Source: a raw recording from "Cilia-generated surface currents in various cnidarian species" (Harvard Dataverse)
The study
The authors filmed live cnidarians of many groups (corals, anemones, corallimorpharians, zoanthids, octocorals, hydrozoans, scyphozoans, cubozoans, a staurozoan) after applying fluorescent beads, to trace any water movement along the body surface and examine whether cilia contribute. There are usually three specimens or colonies per species, with no recorded treatments or controls.

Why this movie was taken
It is one of the recordings in this species survey: Alcyonium sp., colony #1, a soft octocoral (a fleshy colony of eight-tentacled polyps). A concentrated suspension of 63-75 um beads was applied at an unrecorded time. Magnified colour video under red fluorescence lighting, single view. Beads are bright dots, clumps or clouds, or discs when out of focus; tissue and background tints depend on lighting. No tissue stain is recorded and cilia are not labelled. Orientation and um/pixel are unknown; glow enlarges beads. 300 frames, 0.1001 s apart, from 51.0 to 80.9 s of a 148 s video (excerpt chosen for a steady view; one frame in 3 kept, shrunk 4.50x). Beads can also move by sinking, leftover flow or the animal's own movements, or stick in mucus; whole-view shifts and focus or brightness changes can come from the camera or operator.

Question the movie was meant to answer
Do beads move along the colony surface, and if so where, in what direction and how fast?

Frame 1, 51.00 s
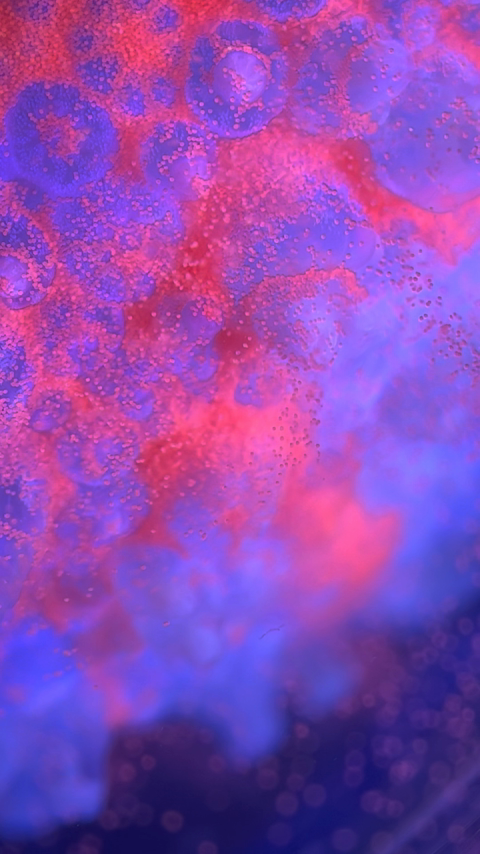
Alcyonium is a colony of small, eight-tentacled polyps embedded in a fleshy shared tissue, the coenenchyme, which is stiffened by calcareous sclerites and threaded by canals linking the polyps' gut cavities. Polyps expand by taking in water and withdraw by muscle contraction. In octocorals generally, a ciliated groove in the pharynx (the siphonoglyph) drives water inward, while cilia on outer epithelia, where present and active, could carry water and mucus across the surface. The beads test for such surface transport, although they are large and may sink or stick in mucus.

The colony appears largely contracted: its surface is packed with rounded mounds of unequal size, probably withdrawn polyps, and I can make out no clearly extended tentacle crown. Several mounds have a ring around a central pit or knob, probably the site where a polyp has folded inward, though the oral opening itself is not resolved. Beads already dust the mounds, crowd the furrows and line one curved tissue ridge, which fits settling into low ground or capture in mucus as well as delivery by currents. Other beads lie beyond the colony's edge, out of focus. One frame cannot reveal transport; sustained, directed bead movement relative to the tissue would be the evidence for it.

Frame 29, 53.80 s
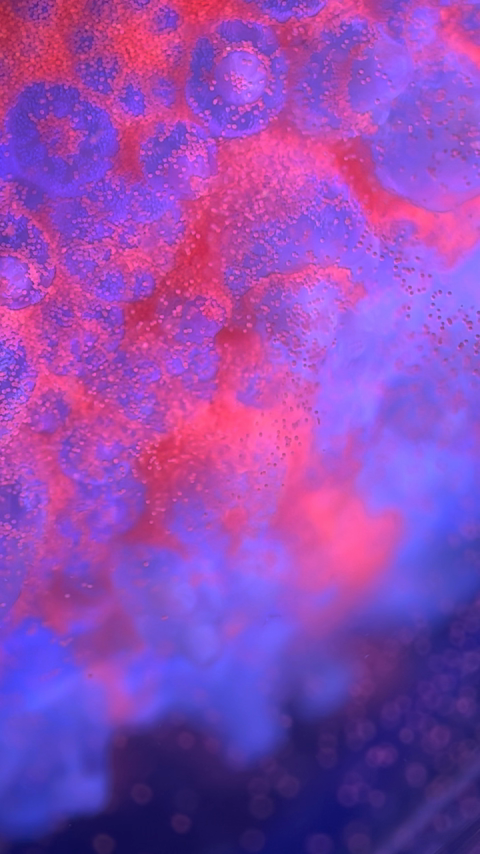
At least one polyp is pulling in while beads stream past it. The small mound under the curved ridge shortens by roughly a quarter in these 2.8 s, its pale face sliding up beneath the ridge, whereas the surrounding tissue holds still. The pale face is therefore probably a polyp body drawn down by its retractor muscles, and the bead-lined ridge the rim of tissue it withdraws into. The muscles themselves are not visible.

The beads fall into two groups. Those crowding the pits, furrows and ridge stay with the tissue, so they are probably resting on the epithelium or held in mucus. Loose beads cross the same surfaces. The trail beside the small mound runs from the colony edge inward, covering about 0.12 of a large ringed mound's width each second, and beads on both flanks also head toward the ringed mound with the pale knob.

Motion from different sides toward one region is hard to explain by the whole colony sliding or by a single uniform current. The beads pass over raised mounds without collecting in the next furrow, so rolling downhill is unlikely too. Cilia beating toward that region could produce it, but so could a leftover eddy or warming by the lamp. Blurred beads outside the colony move inward as well.

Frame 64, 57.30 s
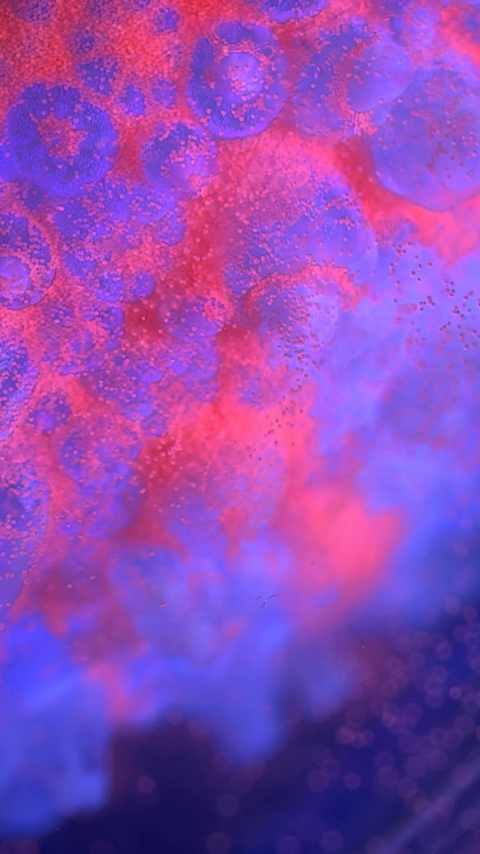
Beads keep converging on the ringed mound with the pale knob, and polyps are still drawing in. The small mound's shortening has slowed sharply, leaving it about a quarter shorter than at the start, while the pale knob of the ringed mound begins to narrow. Different polyps thus seem to withdraw at different times, as expected if each works its own muscles, although a signal spreading through the colony could also stagger them.

The bead trail shortens from its edgeward end because its last beads travel inward and few replace them. Individual beads cross the small mound's shaded side and continue over the larger mound behind it. The slope is not shedding beads outward. Other beads rise along both flanks, curving toward the same knob, at about 0.1 of a large mound's width per second.

The stream runs inward while polyps shrink. A withdrawing polyp should expel water rather than draw it in, so the contraction is a poor explanation for the stream. Ciliary transport toward the polyp-rich part of the colony is plausible, but a leftover eddy or warm rising water could also make flow converge, and the height of the beads above the epithelium is unknown.

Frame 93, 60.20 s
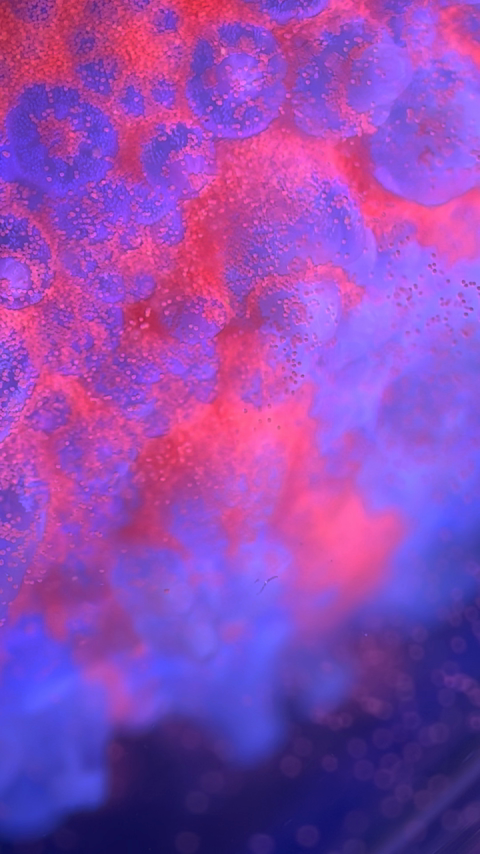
Several polyps are now withdrawing together while the inward bead stream continues. The ringed mound's pale knob narrows and its rim moves inward. The large mound beyond the ridge pulls back its lower margin, and around 58 s its bead-speckled centre shifts and becomes more distinct. Sharpness of the bead-covered tissue elsewhere hardly changes, so this is probably tissue folding inward rather than refocusing. It is withdrawal, with no sign of a polyp opening. The small mound now changes little.

Loose beads move toward the ringed mound from the colony edge and from both flanks, with nearly all tracked beads over the colony heading that way. The trail below the small mound thins at its edgeward end as its remaining beads travel inward at about 0.14 of a large mound's width per second and pass over the mound. The ridge keeps its lining, so beads touching tissue there stay held by shelter or mucus.

Such convergence requires water to leave the colony surface near the knob, probably upward, because much less is seen flowing away sideways. Cilia could drive that, as could a warm plume, and this view cannot separate them.

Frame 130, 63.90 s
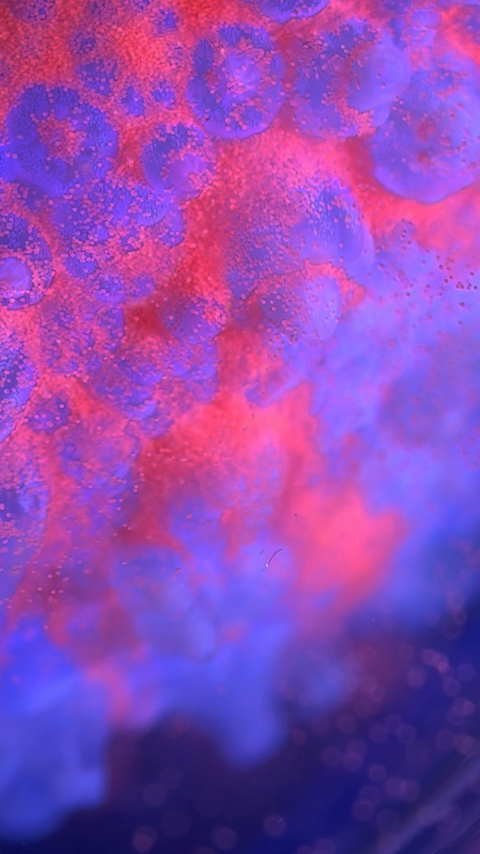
Water over this part of Alcyonium carries loose beads inward, past the small mound and on toward the ringed mound. The bead trail below the small mound shortens progressively from its far end until only a small group remains at the mound's lower face. Its beads do not stop there. They cross the shaded side of the mound and continue over the larger mound behind it, at about 0.14 of a large mound's width per second. Beads on both flanks converge on the same ringed mound at somewhat lower speeds.

Polyps go on withdrawing as this happens. The pale knob of the ringed mound keeps narrowing and its rim breaks into bare lobes separated by bead-filled gaps, probably tissue folding as the polyp is drawn down. The large mound beyond the ridge also contracts a little further.

A sharply focused thread, apparently suspended above the deeper, blurred tissue, moves inward too, but more slowly, at about 0.08 of a mound width per second. The beads in the trail thus move faster than this suspended tracer. That would fit a driver close to the tissue, such as cilia, but the two lie in different places and at unknown depths. The supply of loose beads is running down beside the ridge as well.

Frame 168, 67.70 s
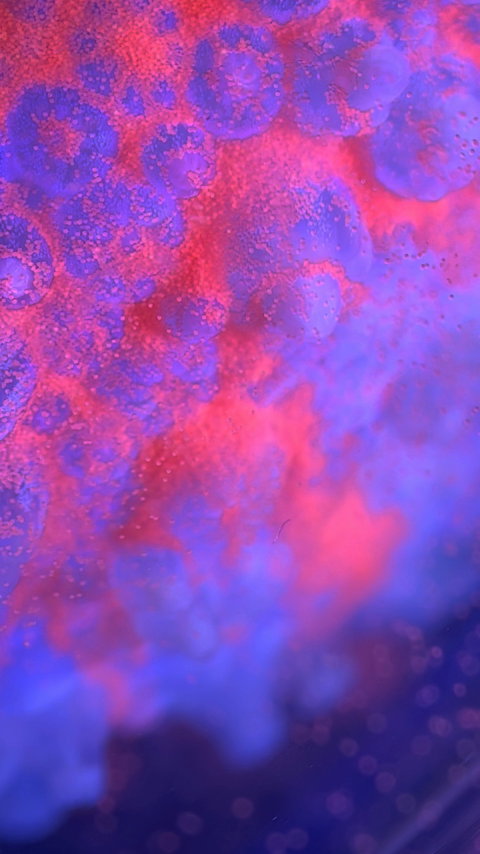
The polyps are still drawing in, though more gently, and the water above them keeps converging on the ringed mound. That mound's knob is now about a quarter narrower than at the start, with bare lobes and bead-filled gaps around it, and the large mound beyond the ridge has pulled its margin in slightly further.

The remaining bead trail below the small mound disappears as its last beads pass inward. Fewer loose beads cross the mound, while those sitting on its pale face stay in the same arrangement and do not clearly increase. They look clearer because the veil of passing beads has gone. Passing beads therefore mostly fail to stick, and the resident ones are probably held in mucus. The ridge stays lined.

The suspended thread advances steadily from the deeper tissue toward the mounds by about a third of a large mound's width in 3.8 s, turning slightly as it goes. It is not touching visible epithelium, so water well clear of the surface is moving too. Cilia can draw such water in behind a surface current, but a leftover eddy or a warm plume would also move it. Bead streams from both flanks still point to the same place, which argues against one uniform current.

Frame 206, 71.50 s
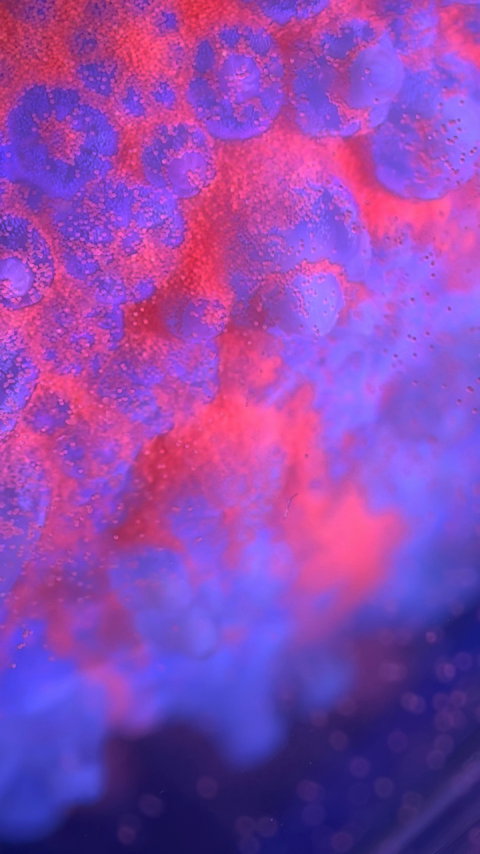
Polyp withdrawal is nearly spent, with the ringed mound and the large mound beyond the ridge shrinking only slightly, and the converging stream over the colony is slowing. Beads approaching the ringed mound from its flank have dropped to about 0.08 of a large mound's width per second, from peaks above 0.1. The thread above the deeper tissue advances about a quarter of a mound width in 3.8 s and fades, probably through rotation or a small change in depth.

Loose beads beside the curved ridge spread out and keep travelling inward, up past the colony's large mounds. More of them are now passing over the near face of the mound beyond the ridge. The ridge stays lined and the small mound keeps its scatter of resident beads now that the passing stream has gone, so beads in contact with epithelium there are probably resting or held in mucus.

The slowing fits a decaying leftover eddy. A steady ciliary current would be expected to persist, unless the beads being tracked have changed height or route, or contraction has altered the ciliated surface. Yet the stream still converges from several sides, so a ciliary contribution remains plausible.

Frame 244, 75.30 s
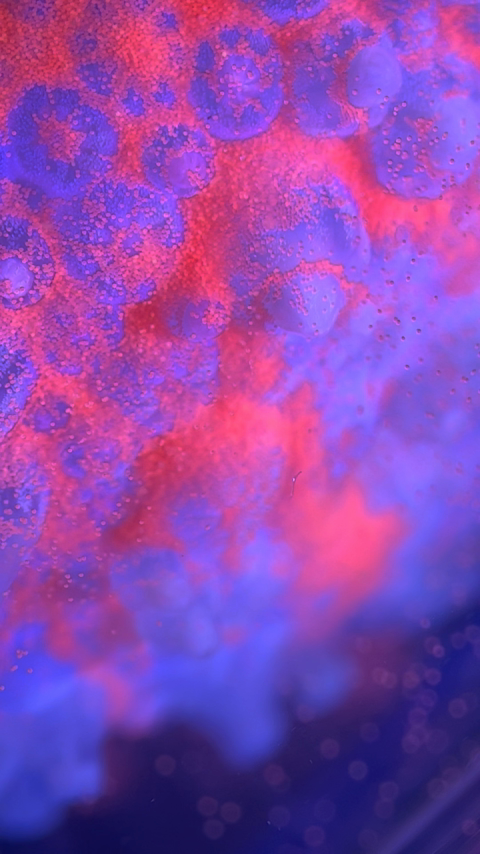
The polyps now change little, yet water continues to bring beads in toward the ringed mound from the edge and both flanks, at a gentler pace. Most tracked beads over the colony move at about 0.06 to 0.07 of a large mound's width per second. The thread above the deeper tissue advances slightly less than a quarter of a mound width in 3.8 s, a little slower than before, and has become clearer again.

Loose beads beside the curved ridge keep heading inward, and many separate beads now cross the large mound beyond it. Their tracks run across its raised face toward the ringed mound without stopping at its centre. They are delivered from open water and are mostly in transit, although whether they skim the epithelium or travel above it is unresolved. The ridge stays lined and the small mound keeps its resident beads, probably through shelter or mucus.

Because the stream persists after most of the withdrawal has ended, polyp contraction is not what sustains it. Its direction also differs from place to place, which a uniform current would not produce. A decaying eddy, a warm plume and cilia all remain possible.

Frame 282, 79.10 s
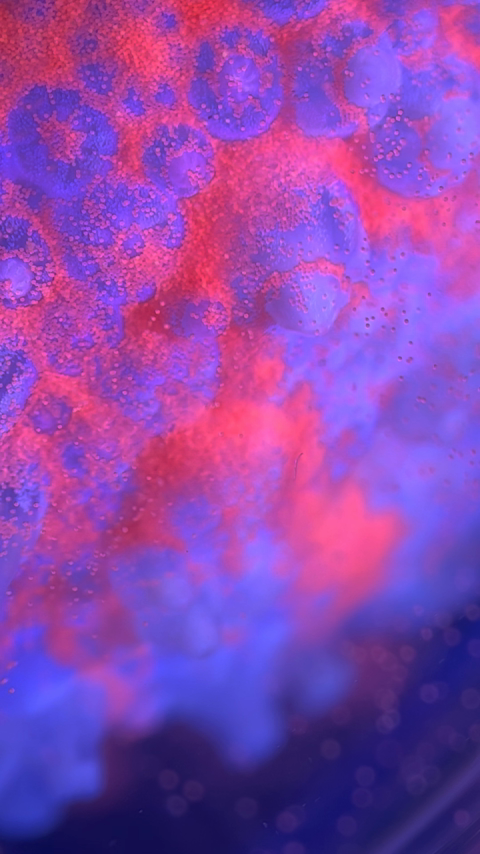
The water beyond the Alcyonium is also moving toward the colony, feeding the flow that converges over the polyps. A blurred trio of beads outside the tissue edge keeps its arrangement while drifting obliquely inward by nearly half a large mound's width in 3.8 s. The thread above the deeper tissue advances only about a fifth. Loose beads over the colony fall between, at about 0.06 to 0.07 of a mound width per second.

The faster outer water shows that the movement is not confined to a thin layer at the epithelium and supports leftover circulation. It does not exclude cilia, because these tracers sit at different, unknown depths and a surface current draws in surrounding water.

On the large mound beyond the ridge, beads cross its face inward and its edge-facing margin clears, while others appear over the gap toward the ringed mound. They are in transit, probably just above the epithelium, though sliding along it is possible. Around the ringed mound beads now arrive from most sides and slow down, with few seen leaving, so water there probably turns upward or beads settle. The ridge and the small mound keep their resident beads, and the polyps remain withdrawn.

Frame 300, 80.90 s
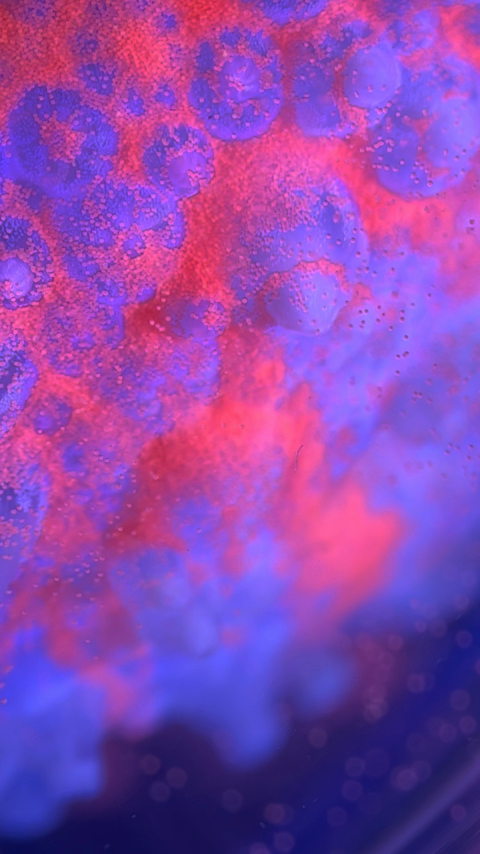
The water around the Alcyonium keeps drifting toward the colony at an even pace, and beads over the polyps still converge. The blurred trio beyond the tissue edge moves obliquely inward by almost a quarter of a large mound's width in 1.8 s, close to its earlier rate. The thread above the deeper tissue advances less than a tenth, slower than at any time in the past several seconds. Beads beside the ridge and over the large mound beyond it continue inward by about two bead widths, so they have not come to rest.

The polyps stay withdrawn. The ridge lining and the small mound's resident beads persist, and these are probably lodged or mucus-held.

Over this excerpt, then, loose beads follow sustained, directed streams across the colony, coming from its edge and both flanks toward the ringed mound. The streams over the colony have weakened, whereas the outer water has hardly slowed. That difference keeps leftover circulation in play, while the convergence is what cilia beating toward the polyps could produce. Neither the height of the beads nor ciliary beating is visible, so the driver is still open.

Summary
Alcyonium polyps share a fleshy, canal-linked coenenchyme, withdrawing by muscle and expanding by taking in water. From 51.0 to 80.9 s several polyps withdraw further while the rest of the colony stays still. The small mound under the bead-lined ridge shortens by about a quarter between 51 and 55 s, then slowly by a little more. The pale knob of the large ringed mound narrows by about a quarter, mainly from 55 to 67 s, and the large mound beyond the ridge pulls in its margin from about 58 s. Little shrinkage follows after about 70 s. Similar pale bodies projecting from bead-edged mounds in a second colony support reading these as polyps.

Meanwhile loose beads stream inward from the colony edge and both flanks, converging near the ringed mound. The trail beside the small mound runs out by about 68 s as its last beads cross that mound. Later, beads cross the large mound beyond the ridge. Other beads stay in folds and on mounds, probably lodged or in mucus.

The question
Yes, beads move across the colony, in organised streams toward the ringed mound. About nine in ten tracked beads over the colony point there between 57 and 69 s. Typical speed is 0.06 to 0.14 large-mound widths per second, or roughly two bead widths. From the bead size that is of the order of 0.1 mm per second, only an estimate because glow enlarges beads. Streams over the colony slow by about a third or more, while blurred beads outside keep near 0.1. The suspended thread slows from about 0.08 to 0.05 between 64 and 81 s.

Contact with the epithelium is not shown, since bead height is unknown. Withdrawing polyps should expel water, and the streams outlast most of the shrinkage, so contraction is not the likely driver. One uniform current cannot converge from several sides. A leftover eddy, a warm plume from the lamp and cilia all could. In black corals, ciliary flow typically moves toward the mouth and near-surface water averages about 0.3 mm per second [PMC13319206], so a ciliary origin is plausible here but untested.

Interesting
First, beads converge on one ringed mound and slow there, and few are seen leaving. Water probably turns upward, or beads settle. Confidence is high for the convergence and low for the cause. Side-view filming of live colonies, colonies with arrested cilia and fixed colonies, in settled water with the lamp dimmed, would separate cilia from eddies and heating.

Second, polyps withdraw at different times, and as the knob narrows its rim forms bare lobes separated by bead-filled gaps, clearest from 67.7 s. The gaps could be grooves between infolding sectors, perhaps reflecting eightfold symmetry. Confidence is high for the withdrawal and low for the symmetry, as I cannot count eight reliably. Bead landing is one possible trigger. Filming before and after beads are added, and through re-expansion, would tell.

Third, small mounds sit among much larger ones. They may be young polyps budding from the coenenchyme, or similar polyps withdrawn further. The size range is clear; its meaning is a guess. Following marked mounds through expansion and over weeks would separate these possibilities.

